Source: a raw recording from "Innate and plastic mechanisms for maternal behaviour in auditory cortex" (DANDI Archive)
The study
Mouse pups away from the nest emit ultrasonic distress calls, and virgin females can learn to retrieve them while co-housed with a mother and litter. The authors imaged excitatory or inhibitory neurons in the auditory cortex of female mice during tones, pup calls and calls morphed in tempo, to ask how much of the cortex's sensitivity to calls is innate and how experience and oxytocin shape it.

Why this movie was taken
It is one of many recordings made at baseline, first retrieval and 24 h later. This C57BL/6 virgin had just begun to retrieve pups. Pup calls with changed intervals between syllables were played; sound times are not stored, so no brightening can be tied to a call. One grey panel shows in vivo two-photon imaging of a calcium indicator (type not recorded) in excitatory neurons; a cell brightens as calcium rises with firing. The clip has 232 frames, about 0.26 s apart (59.14 s), from raw frames 524-757 of 820. It is a 3-frame running mean (0.8 s), lightly smoothed, with fixed contrast and no motion or bleaching correction, so brief events are blurred and shifts of the picture may remain. Scale is not recorded; orientation may be rotated or mirrored. The clip was not chosen for its content and may be uneventful.

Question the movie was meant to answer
Do excitatory neurons in the auditory cortex respond to pup calls of different tempo at this stage, and which ones?

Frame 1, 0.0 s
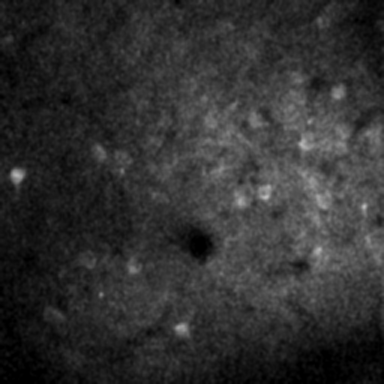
Excitatory neurons of the auditory cortex, probably mostly pyramidal cells, sit here in a felt of dendrites and axons, and together they turn incoming sound into spikes. Each spike opens voltage-gated calcium channels; calcium binds the indicator within tens of milliseconds and is then pumped out more slowly, so a burst of firing should appear as a quick brightening with a slower fade. The experiment asks which of these cells fire when pup calls are played at altered tempo, in a virgin female that has only just begun retrieving.

At this moment a minority of cell bodies stand out. One of a central pair forms a ring around a dim centre, as expected when indicator fills the cytoplasm but stays out of the nucleus. A few others, including an isolated cell at the sparsely labelled edge with a short process that is probably a dendrite, look filled, which could mean high expression, strong calcium load or a focal plane that misses the nucleus. The diffuse glow between somata is neuropil, denser on the side with more labelled cells, where expression or optical access is probably better. The round dark gap is probably a blood vessel, which holds no indicator. A single frame cannot separate resting brightness from firing, so none of these cells can yet be called active or at rest.

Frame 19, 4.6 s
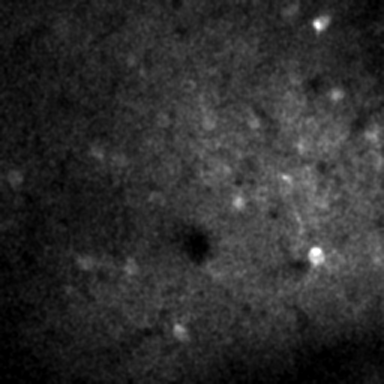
Individual excitatory neurons are firing at different times rather than together. The isolated cell at the sparsely labelled edge and the ring-shaped one of the central pair dim over the first two seconds, as expected when calcium is pumped out after a burst, so both were probably already active as the clip began. The ring cell's partner stays visible and the vessel gap holds its place, so a focus shift is a less likely cause.

The outermost neuron on the densely labelled side brightens abruptly by 3.1 s and is still bright at 4.6 s, suggesting a strong burst or continued firing as well as slow calcium clearance. Another, beside the smaller dark gap, jumps between 4.1 and 4.6 s. A thin curved process and a bright spot beyond it light up slightly earlier: they are well up by 3.8-4.1 s, while that soma is still at rest, and they peak at 4.4 s, before it does. That lead, and the lack of a visible connection, make them more likely the dendrite and branch point of a different, out-of-plane neuron, loaded by back-propagating spikes or a dendritic calcium spike. Most other somata change little: activity is sparse, whether sound-driven or spontaneous.

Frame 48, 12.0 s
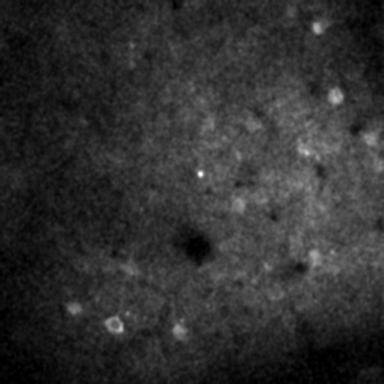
Excitatory neurons keep taking turns, but by 12.0 s several are active close together. The neuron beside the smaller dark gap stays bright to 5.9 s, then fades over several seconds as calcium is cleared. The curved process is already nearly gone by 5.9 s, as expected if a thin dendrite, with its high surface-to-volume ratio, extrudes calcium faster than a soma.

A ring-shaped neuron below the dense labelling lights up between 6.7 and 7.4 s, peaks near 7.7 s and has largely faded by 10.8 s, fitting a single burst. At about 7.5 s a row of points above the vessel also brightens, probably segments or boutons of one process. A second ring-shaped cell, on the sparsely labelled side, gives a small signal at 7.2 s, returns to invisibility, and is much brighter at 12.0 s, when its neighbour, the outermost neuron and the compact cell below that one also start to brighten. The tissue jolts sideways by about a sixth of a soma width just then, so movement may contribute to the first frames, though such a small shift would not make absent somata appear. Shared input, perhaps sound, could recruit them, but coincidence remains possible. A point-like spot bright at 9.5 and 12.0 s but dim between is probably a spine, bouton or dendrite cross-section with repeated calcium entry.

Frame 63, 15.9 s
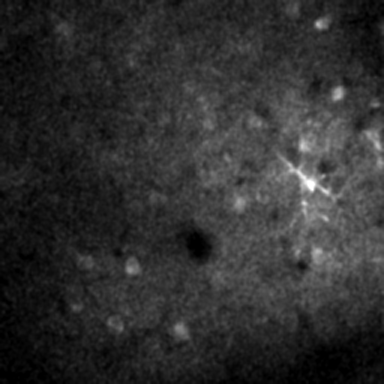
The cluster of neurons recruited near 12 s peaks and winds down, then one branched neuron fires alone. The ring cell, the compact cell, the ring cell's neighbour and the outermost cell peak in turn between about 12.5 and 13.6 s, well after the jolt at 12.0 s has ended, which strengthens the case for shared input. The ring cell fades by 14.6 s, while the outermost cell dims more slowly, suggesting longer firing or a larger calcium load. Another neuron near the ring cell is half risen at about 13.1 s, so recruitment is staggered.

At 15.4 s a faint line appears in the neuropil, and by 15.9 s a compact centre and several radiating processes shine together. A sideways shift of about a tenth of a soma width occurs as they appear, but the somata around them persist unchanged, so calcium entry is the better explanation. Calcium has therefore entered many branches within about half a second. The centre is as wide as the neighbouring somata and its main branches leave it in opposite directions, so it is probably a small cell body with in-plane dendrites, loaded by its own spikes travelling back into the branches; a branch point of a deeper neuron's apical tuft is less likely but possible.

The 12.0 s point fades as the row of points above the vessel lights up again in the same places as near 7.5 s, peaking near 13.8 s. They are probably segments or boutons of one process.

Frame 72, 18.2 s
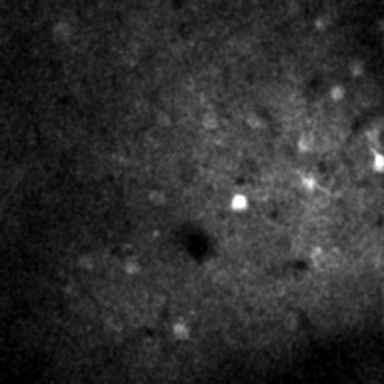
The branched neuron's calcium event ends as two other neurons start firing, so activity is passing between single cells again rather than spreading through a group. Its processes are brightest around 16.4 s; the thin lower branches have almost gone by 17.4 s, the thicker trunks shorten and dim next, and the compact centre is still glowing at 18.2 s. The trunks fall to half in about 1.0-1.3 s, the centre in about 2.5 s. Thin branches probably extrude calcium faster because they have more membrane per volume; in other cortical neurons imaged in vivo, calcium signals also rise and decay more slowly in the soma than in the dendrites (PMC6974354). What is left at 18 s is a soma-sized glow, which favours a cell body.

A neuron at the far edge of the dense labelling brightens from about 16.6 s, together with a short process that is probably its proximal dendrite. The central cell between the branched neuron and the vessel, steady until 17.4 s, is intense by 17.9 s, suggesting a strong burst. Both stay bright at 18.2 s. The three onsets, near 15.6, 16.9 and 17.9 s, are about a second apart, which argues against one brief common trigger, though different response delays to sound remain possible.

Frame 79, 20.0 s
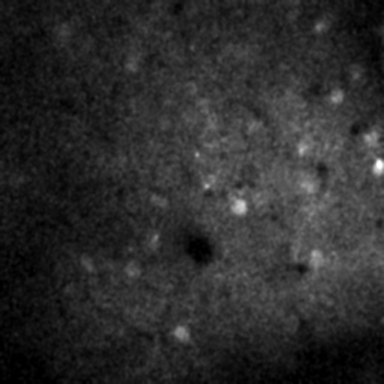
The two recently active neurons are clearing calcium while a few other structures fire briefly, and a jolt of the brain follows at the end. The central cell dims steadily from 18.4 s while the tissue is nearly steady, so its fade probably reflects the end of a burst. The far-edge neuron stays bright longer, fitting continued firing or a larger calcium load.

The normally steady cell on the sparsely labelled side brightens from 18.7 s, peaks at 18.9 s and is back near its usual level by 19.7 s. A soma on the vessel's far side peaks at about 19.5 s, and the row of points above the vessel, in the same places as near 13.8 s, rises between 18.9 and 19.2 s. All of these start while the tissue is displaced by well under a tenth of a soma width, so they are probably short calcium events rather than effects of movement.

Only from about 19.5 s does the picture move together, by roughly a quarter of a soma width at 20.0 s, the largest jolt so far. The loss of the far-edge cell's process by then cannot be read as clearance alone. The branched neuron's centre fades into a broader, soma-sized glow by 19.7 s, consistent with a cell body near this depth, though the movement could also spread the signal.

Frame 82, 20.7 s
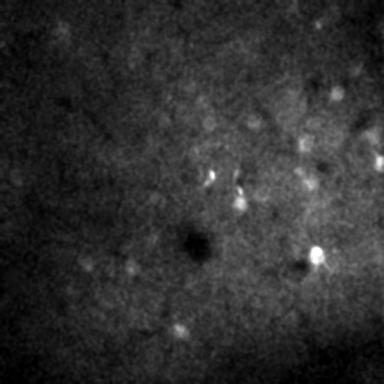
The neuron beside the smaller dark gap fires strongly again as the brain settles back from its jolt, and nearby dendrites take up calcium. Its soma is dim at 20.0 s, clearly brighter at 20.2 s and intense by 20.5-20.7 s, with two thin processes showing at its base. Neighbouring somata show no comparable rise, so a burst with rapid calcium entry is more likely than a focus change alone. The processes are probably proximal dendrites, loaded by back-propagating spikes.

The central cell nearest the vessel differs: a segmented process appears above it while its soma does not brighten, so the process may belong to another neuron. Beside the row of points above the vessel, a short, bright, rod-like segment grows about threefold between 20.0 and 20.7 s. Both strengthen while the tissue is returning to the position it held at 19 s, when neither was visible, so local calcium entry is a better explanation than dendrites drifting into the plane, although a small change in depth cannot be excluded. The far-edge cell's process also shows again.

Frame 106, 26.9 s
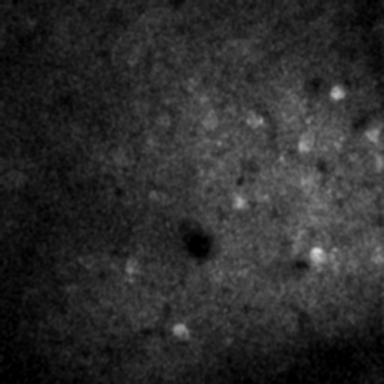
Firing has become sparser: one neuron's strong burst winds down while a second fires alone. The neuron beside the smaller dark gap brightens a second time at about 21.5 s, to its highest level at 21.8 s, so a further volley of spikes adds to its calcium load. It then fades gradually through 26.9 s without returning to its dim 20.0 s level. The compact neuron beside another dark gap, one of the group active near 13 s, brightens sharply between 22.8 and 23.8 s and dims over the next three seconds. Its neighbours stay steady, so a single-cell burst is likelier than a focus change. The far-edge neuron also fades.

The rod-like and segmented processes peak at 20.7-21.0 s and lose most of their signal by about 22 s. The tissue is then nearly still, so calcium clearance explains their loss more simply than a change of plane, and the speed is what thin dendrites should show. A point in the neuropil stands out at 24.8-25.9 s, then fades, probably brief calcium entry in a spine, bouton or dendrite cross-section.

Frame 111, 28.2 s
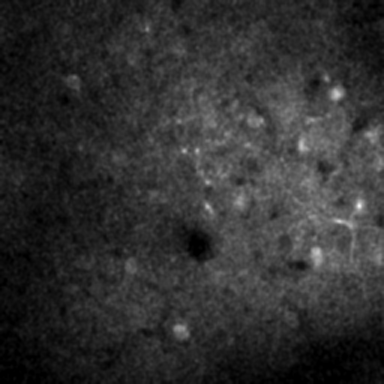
Calcium begins to rise in many structures at once, the most widespread event so far. A short segment of a branched process near the far edge shows at 27.4 s, a thin side branch follows by 27.6 s, and a compact spot beside it brightens until 28.2 s. The row of points above the vessel lights up from 27.6 s in the same places as near 13.8 and 19.2 s. Next to the vessel a new rod-like segment appears; it lies clearly away from the one of 20.7 s, so it is another stretch of dendrite. By 28.2 s a faint ring-shaped cell far from the vessel is joining, and the neuropil glow has grown by more than a tenth on both the densely and the sparsely labelled sides.

The picture does not shift sideways during this second, and the resting somata and dark gaps keep their shape. A common input that loads many dendrites is therefore likelier than a change of plane, with back-propagating or dendritic spikes carrying calcium into the branches. A small movement in depth could still help reveal some of them. The neuron beside the smaller dark gap only continues its earlier fade.

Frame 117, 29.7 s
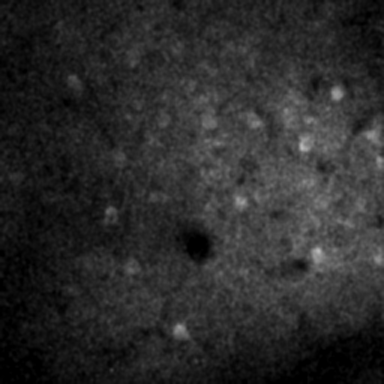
The widespread calcium event reaches its peak and passes, and two ring-shaped neurons fire within it. The one far from the vessel, faint at 28.2 s, peaks at 28.7 s. Beside the vessel, away from the densely labelled side, a second ring-shaped cell appears by 28.4 s and is brightest at 28.9 s, with a thin process above it, probably its apical dendrite, and a short one below. Its processes fade first, while both somata are still visible at 29.7 s, as expected if thin branches clear calcium faster.

The neuropil is brightest at about 28.7 s, roughly a sixth above its earlier level on the dense side and more on the sparse side, and is back down within a second. The far-edge process and its spot peak first, near 28 s, then the row of points, then the rod-like segment near 28.5 s and further thin processes by 28.7 s. This staggered order, with the tissue steady, fits calcium entering and leaving separate dendrites better than one slice moving through the plane, in which they would come and go together. Shared input, an arousal change or sound could recruit them all; nothing here tells which.

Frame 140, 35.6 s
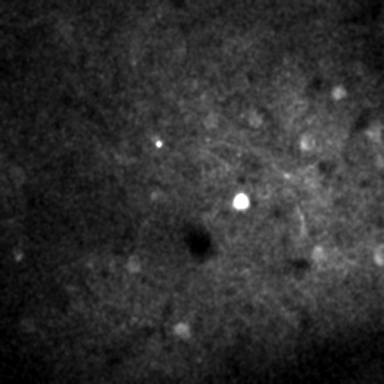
Two neighbouring neurons fire in succession, and the second holds a very high calcium load. The ring-shaped cell of the central pair rises from 31.2 s, is brightest near 32 s and is faint by 33.5 s, fitting a short burst. Its partner, the central cell that burst near 17.9 s, stays at its usual level until 33.0 s, then reaches the display ceiling by 33.5 s and remains there at 35.6 s, suggesting an intense or prolonged burst. Clipping hides its true peak, any early decay and the nucleus. The steady vessel and surrounding somata argue against movement as the cause.

By 35.6 s, a curved process and a small bright node light up in the neuropil. They lie where the bright spot and curved process lit near 4.4 s, so the same dendrite has probably taken up calcium a second time. The branched neuron's centre, about two soma widths away, does not brighten with them, and neither does the cell beside the smaller dark gap, so they probably belong to another neuron, out of the plane. They appear about two seconds after the central cell's rise and do not visibly join it. An intense isolated point farther away may be a dendrite seen end-on.

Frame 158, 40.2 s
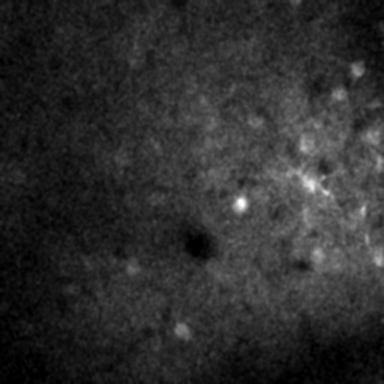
The heavily loaded central neuron is slowly clearing its calcium, and the branched neuron fires again as this ends. The loaded soma stays at the display ceiling through 37.9 s, its saturated area shrinking, and is clearly dimmer at 40.2 s. Prolonged firing could add to slow extrusion, and clipping hides the start of the decay. The isolated point is almost gone by 37.9 s, as expected if a small compartment clears faster. The thin processes seen at 35.6 s have mostly faded by 37.1 s.

By 40.2 s, a compact centre and several branches light up at the same place as in the earlier event near 16 s, so the branched neuron is active again. The 35.6 s node lies close to one of its branches but is probably not part of it, since the node lit while this centre stayed dark.

Short processes near the far edge, in about the same place as near 28 s, show from 39.2 s, and a soma just beyond the compact cell, faint at 39.4 s, also stands out by 40.2 s. Shared input could explain this. The tissue shifts by about a tenth of a soma width over the same second, so movement may contribute.

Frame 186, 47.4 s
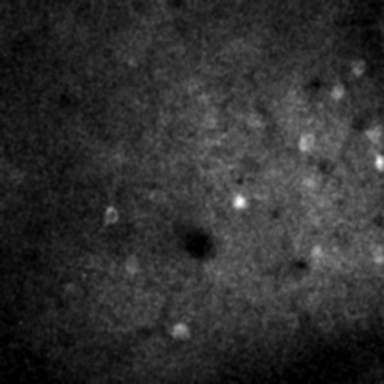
Two excitatory neurons burst at nearly the same time, and a third fires later by itself. Between 41.5 and 42.0 s, the heavily loaded central neuron returns to the display ceiling before clearing its earlier calcium, so it has fired again. The far-edge neuron, last active near 17 s, saturates in the same half second, with a process that is probably its proximal dendrite. The soma beyond the compact cell also peaks then, after a slower rise that began with the branched neuron's event. Shared input is plausible, but most neighbours stay steady. The central cell then fades smoothly over five seconds, consistent with slow extrusion of a large load. The far-edge cell instead brightens again between 45.1 and 46.1 s, so it fires a second, smaller burst before its decline.

The branched neuron again loses its branches first, by 42.5 s; its trunks halve in about a second. A glow of the same size as neighbouring somata is left, fading in place. This repeat strengthens the case for a cell body near this depth rather than a tuft.

By 47.4 s, the ring-shaped cell beyond the vessel that was active near 28.9 s appears again. Surrounding somata barely change this time, which supports true firing in both episodes.

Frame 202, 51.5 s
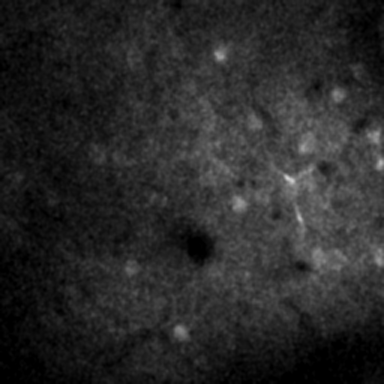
Single neurons take turns firing again, and by 51.5 s calcium has filled a branched set of dendrites. The ring cell beyond the vessel stays bright until 48.1 s, then fades to near invisibility by 50.2 s, fitting one short burst. At 48.1-48.4 s thin processes light up as well, including the far-edge process that was active near 28 s, when this ring cell also fired; the tissue is steady, so this is probably brief calcium entry. The two heavily loaded neurons keep dimming as they clear calcium. By 50.2 s a compact, elongated structure far from the dense labelling brightens sharply, peaks at 50.7 s, then looks rounder and dimmer at 51.5 s; it may be a small soma or thick dendrite.

Between 50.9 and 51.5 s, a forked node and its branches light up on the far side of the central neuron from the vessel. The node and the lower curved branch lie exactly where the bright spot and curved process lit near 4.4 and 35.8 s, and about two soma widths from the branched neuron's centre, which stays dim. So this is the third event of a separate dendrite, probably of an out-of-plane neuron. The neuropil dims and the tissue shifts slightly over the same second, so some depth movement may have helped reveal its branches.

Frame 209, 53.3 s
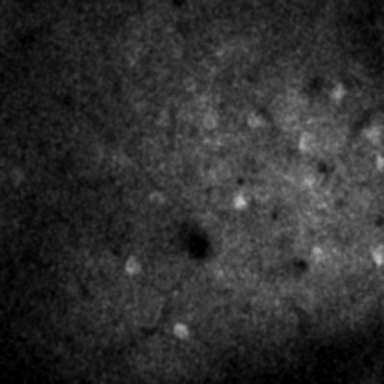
The brain has probably moved slightly in depth while the forked dendrite clears its calcium. From 51 to 52 s the neuropil over the whole field dims by about a tenth, the picture shifts sideways by about a seventh of a soma width, and a dark channel, perhaps a capillary, comes into view near the steady cell on the sparsely labelled side; by 53 s all of this has recovered. The fork and its lower branch fade from 51.7 s and are almost gone by 52.5 s. The same dendrite faded about as fast near 4.4 and 35.8 s, when the plane was steadier, so clearance alone can explain much of its loss.

The compact structure far from the dense labelling narrows to a thin slanted process by 52.2-53.0 s, then nearly disappears. It may be a dendrite clearing calcium, or the edge of a soma leaving the plane.

The central loaded neuron becomes smaller and sharper, and a soma on the vessel's far side, last active near 13 s, stands out a little more by 53.3 s. The ring cell beyond the vessel that fired near 47.6 s stays dark. These modest changes follow the shift, so none is secure evidence of new firing. A faint soma-sized glow persists beside the former fork, where the branched neuron's centre lies.

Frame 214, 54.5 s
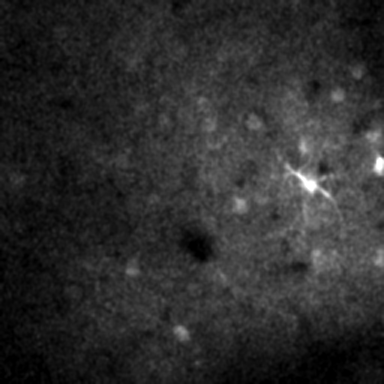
The branched neuron fires for a third time, with a load about as large as in its first event, and the far-edge cell fires about half a second later. The faint glow seen at 53.3 s brightens in place by 53.5-53.8 s with two opposite trunks, while the vessel and neighbouring somata are still nearly steady, so calcium entry rather than movement starts it. The centre saturates by about 54.0 s, and thinner branches then stand out farther away, consistent with back-propagating spikes or a dendritic calcium spike. The glow itself becomes the hub, again at the same place, which fits a small soma that sends out these dendrites.

The far-edge cell climbs from 53.8 s to the display ceiling by 54.5 s. It also followed this neuron's earlier events, by one to one and a half seconds near 16.9 and 41.7 s, so shared input or a local connection becomes more plausible, although three pairs cannot prove it. The soma beyond the compact cell rises weakly from 53.8 s; it brightened near 18 and 42 s too, so it may belong to the same group.

From about 54.3 s the tissue jolts by about a sixth of a soma width, and the slight dimming or narrowing of the central and steady cells is probably due to that.

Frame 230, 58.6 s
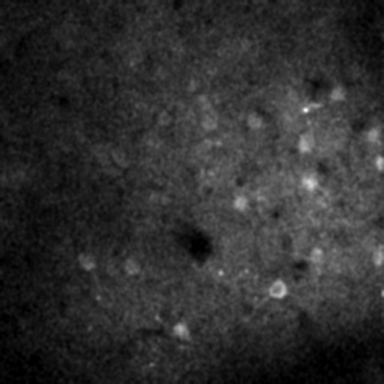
Calcium clears from the branched neuron as a new set of neurons starts firing. Its thin branches are gone by 55.3 s and its trunks by 56.6 s, while a rounded centre of ordinary soma size still glows at 58.6 s. This repeats the earlier order, so a cell body is again favoured. The far-edge cell also dims slowly.

By 56.6 s, several points light up together beside the steady cell on the sparsely labelled side, peak near 57 s and mostly fade by 58.6 s, while that soma changes little. They are probably cross-sections of one neuron's dendrites, loaded by a shared calcium event; a small jolt of the tissue near 57 s overlaps them, but they outlast it.

By 57.9 s a faint ring-shaped soma on the vessel's far side brightens, the one that flickered near 19.5 s; it is not the ring cell of 28.9 and 47.6 s, which stays dark. Between then and 58.6 s, the ring-shaped neuron below the dense labelling, last active near 7.7 s, brightens with a thin process, and a bright spot and short process appear beside the compact cell's dark gap. The vessel and most somata hold nearly still, favouring real firing, at least in that ring cell. Shared input is possible, but without sound times a call response cannot be claimed.

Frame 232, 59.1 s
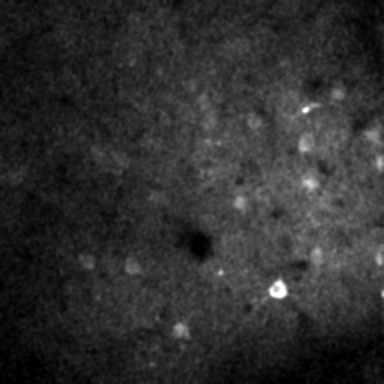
The ring neuron below the dense labelling is still firing or accumulating calcium as the clip ends. Its cytoplasm climbs from moderate at 58.6 s to the display ceiling in places by 59.1 s, while the nucleus stays dimmer and neighbouring somata do not rise with it. The same cell burst near 7.7 s and was then almost invisible for some fifty seconds, so it is a neuron whose resting signal is too faint to see, not a newly exposed one. With the tissue steady, a real burst is much likelier than a focus change; the running mean may blur an abrupt onset into this half-second climb. Its tapered soma suggests a pyramidal cell.

Beside the compact cell's dark gap, the bright spot and its curved process intensify, and a faint extension appears on the spot's other side. This is probably a dendrite with a thickening or branch point, loaded with calcium at about the same time as the ring cell. Shared input is possible.

The faint ring-shaped soma on the vessel's far side dims and its thin process fades, fitting clearance. Activity remains sparse, and its relation to pup calls stays unresolved.

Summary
Excitatory neurons turn sound and local input into spikes; each spike admits calcium, which brightens the indicator and is then cleared over seconds. Here firing was sparse and mostly passed between single cells, with a few shared moments: five neurons peaked in turn between 12.5 and 13.6 s, the central and far-edge cells burst together at 41.7 s, and near 28.7 s two ring cells, several dendrites and the neuropil all brightened within about a second and a half. The central cell beside the vessel burst near 17.9 s, then more strongly at 33.5 and 41.7 s. The ring cell beyond the vessel fired near 28.9 and 47.6 s. The ring cell saturating at 59.1 s had already burst near 7.7 s.

One branched neuron fired at 15.6, 40.2 and 53.8 s. Its centre has the size of the other somata and held its place, and a round cell body lies there in another recording of this mouse's field, so it is probably a soma with in-plane dendrites. A separate forked dendrite, about two soma widths away, filled at 4.4, 35.8 and 51.7 s, when the branched neuron did not. Small sideways jolts, largest at 20.0 s (about a quarter of a soma width), and a probable depth shift at 51-52 s make some changes ambiguous.

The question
This movie answers it only in small part. It shows that some excitatory neurons in this field fire, and which: the central, far-edge and branched neurons, the compact and outermost cells, the cell beside the smaller dark gap, and several ring cells, most of them more than once. Many other visible somata change little; since population imaging misses many events of one or two spikes (PMC8060029), they need not be silent. It cannot show that pup calls drove any of this, or that tempo mattered, because sound times are missing and spontaneous firing would look the same. One recording also cannot show what is special about first retrieval. Aligning these traces to call onsets over repeated trials would be needed.

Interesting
1. In all three of the branched neuron's events its trunks fell to half in about 1.0-1.3 s and its centre in 2.3 s or more (the centre is partly clipped, but its unclipped rim is also slower). Faster extrusion from thin dendrites probably explains this; slower somatic kinetics are known from other cortical neurons in vivo (PMC6974354). Confidence is fairly high. Faster volumetric imaging and sparse labelling would trace the order of calcium entry.

2. Some neurons are practically invisible between bursts: the late ring cell vanished for about fifty seconds between its two events, and the ring cell beyond the vessel did so for nearly twenty. Low resting calcium and a dim unbound indicator probably explain this, so picking cells by resting brightness would miss responders. Confidence is fairly high. A calcium-insensitive nuclear marker would reveal silent cells and depth shifts.

3. The far-edge cell followed each of the branched neuron's three events by about 0.5-1.5 s, and a third cell rose near the same times. Shifting one trace in time against the other did not reproduce their correlation, but three events are few. Shared sound input, local connections, arousal or chance could explain it; confidence is low to moderate. In other work, some auditory cortex neurons change their activity with brief spontaneous whisking bouts (PMC13326863), so motion-corrected traces should be compared with call times and with whisker, running or pupil records.

